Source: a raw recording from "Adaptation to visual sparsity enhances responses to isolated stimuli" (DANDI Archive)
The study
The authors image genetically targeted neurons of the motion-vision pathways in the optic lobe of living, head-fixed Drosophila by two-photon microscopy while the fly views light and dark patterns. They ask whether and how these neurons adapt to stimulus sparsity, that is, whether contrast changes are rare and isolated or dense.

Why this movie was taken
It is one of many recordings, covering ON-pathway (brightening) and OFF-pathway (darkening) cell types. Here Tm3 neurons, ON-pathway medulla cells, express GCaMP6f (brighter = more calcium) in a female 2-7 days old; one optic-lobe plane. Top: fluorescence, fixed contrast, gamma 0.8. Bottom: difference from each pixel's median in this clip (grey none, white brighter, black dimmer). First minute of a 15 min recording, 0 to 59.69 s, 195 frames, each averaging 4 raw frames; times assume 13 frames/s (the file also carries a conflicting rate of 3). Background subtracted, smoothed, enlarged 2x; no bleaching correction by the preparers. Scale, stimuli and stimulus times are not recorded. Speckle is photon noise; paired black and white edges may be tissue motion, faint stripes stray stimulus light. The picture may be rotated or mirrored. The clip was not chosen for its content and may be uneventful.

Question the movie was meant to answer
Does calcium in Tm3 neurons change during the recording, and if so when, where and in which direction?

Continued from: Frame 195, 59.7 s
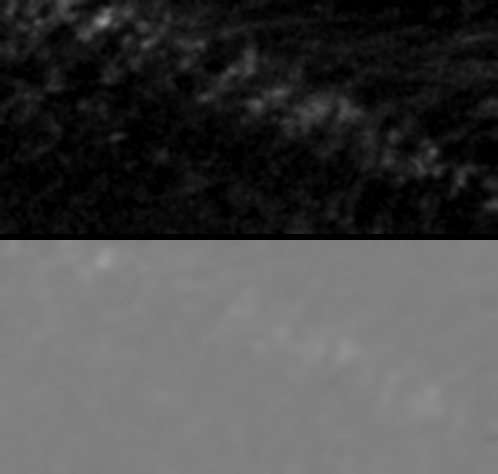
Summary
Tm3 neurons are ON-pathway medulla cells. From other work, light reduces L1's inhibitory glutamate release, so Tm3 depolarizes, takes up calcium and excites T4, the first direction-selective ON cells. Here nearly every arbor starts above its own median for the minute, and most roughly double at 0.3 s to several times that median; the end arbor peaks later, near 2 s. Signal then falls unevenly, with a partial recovery near 7.5 s: by 8.6 s the cluster has lost most of its excess while the end arbor stays strong, and by about 14.5 s nearly all arbors are level. A light-driven calcium response that decays is the likeliest cause. Two other Tm3 recordings in this dataset also rise at the start and stay high for about 10 to 18 s, while an OFF-cell (Tm1) recording dims. Since Tm3 responds transiently to a light step (PMC6845231), so long an elevation suggests continuing input. Movement through the focal plane complicates its size; bleaching may add a little. Afterwards the population sits low, and brief episodes involve different arbors at about 20, 32, 43 to 46, 50, 53, 56 and 58 to 59 s. A modest excess remains at 59.7 s.

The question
Partly. Tm3 calcium probably changes in both directions. It is highest across the band at about 0.3 s, and near 2 s in the end arbor, and falls to baseline by 14.5 s. It probably rises briefly at 20.0 to 20.6 s (inner cluster, mid-band, then the chain toward the end), 32.3 s (mid-band to end), 42.5 to 46 s (most of the band), 49.5 to 50.5 s (chain and mid-band, then cluster), 52.9 to 54.5 s (mid-band and cluster), 56.3 to 56.6 s (mid-band) and 58.2 to 59.1 s (mid-band first), falling after each. The mid-band lies about a third below its median for much of 27 to 42 s. Bleaching cannot cause the rises. Movement and focus shifts accompany many changes, so their sizes, and some small events, are uncertain. Without stimulus times, the movie cannot show that these are visual responses or that Tm3 adapts.

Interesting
1. The end arbor is still about four times its median at 8.6 s, when the cluster has lost most of its excess. Cells may differ in drive or calcium clearance. Confidence is moderate that they differ, low on cause, because tilt could contribute and this arbor lies at the edge of the field. Repeat laser and display onset separately, with a co-expressed calcium-insensitive red marker, and compare blind flies.

2. Late episodes peak at different times along the band, notably at 43 to 46 s, near 50 s and at 58 to 59 s. Contrast may be reaching cells in turn, the fly may be moving its retinas (PMC10103069), or neighbouring circuits may be shaping the timing. Confidence is moderate for staggering, low for a travelling pattern. Map each arbor's receptive field, then align its signal to known stimuli and repeat in darkness while tracking the retina.

3. The brain moves in jerks, with fibres vanishing and returning within about 0.4 s near 2 s. Proboscis, muscle or gut movement could do this, and behavioural state might also alter Tm3 activity. Confidence is fairly high for movement, low for its source. Film the fly while imaging volumes with the red marker.

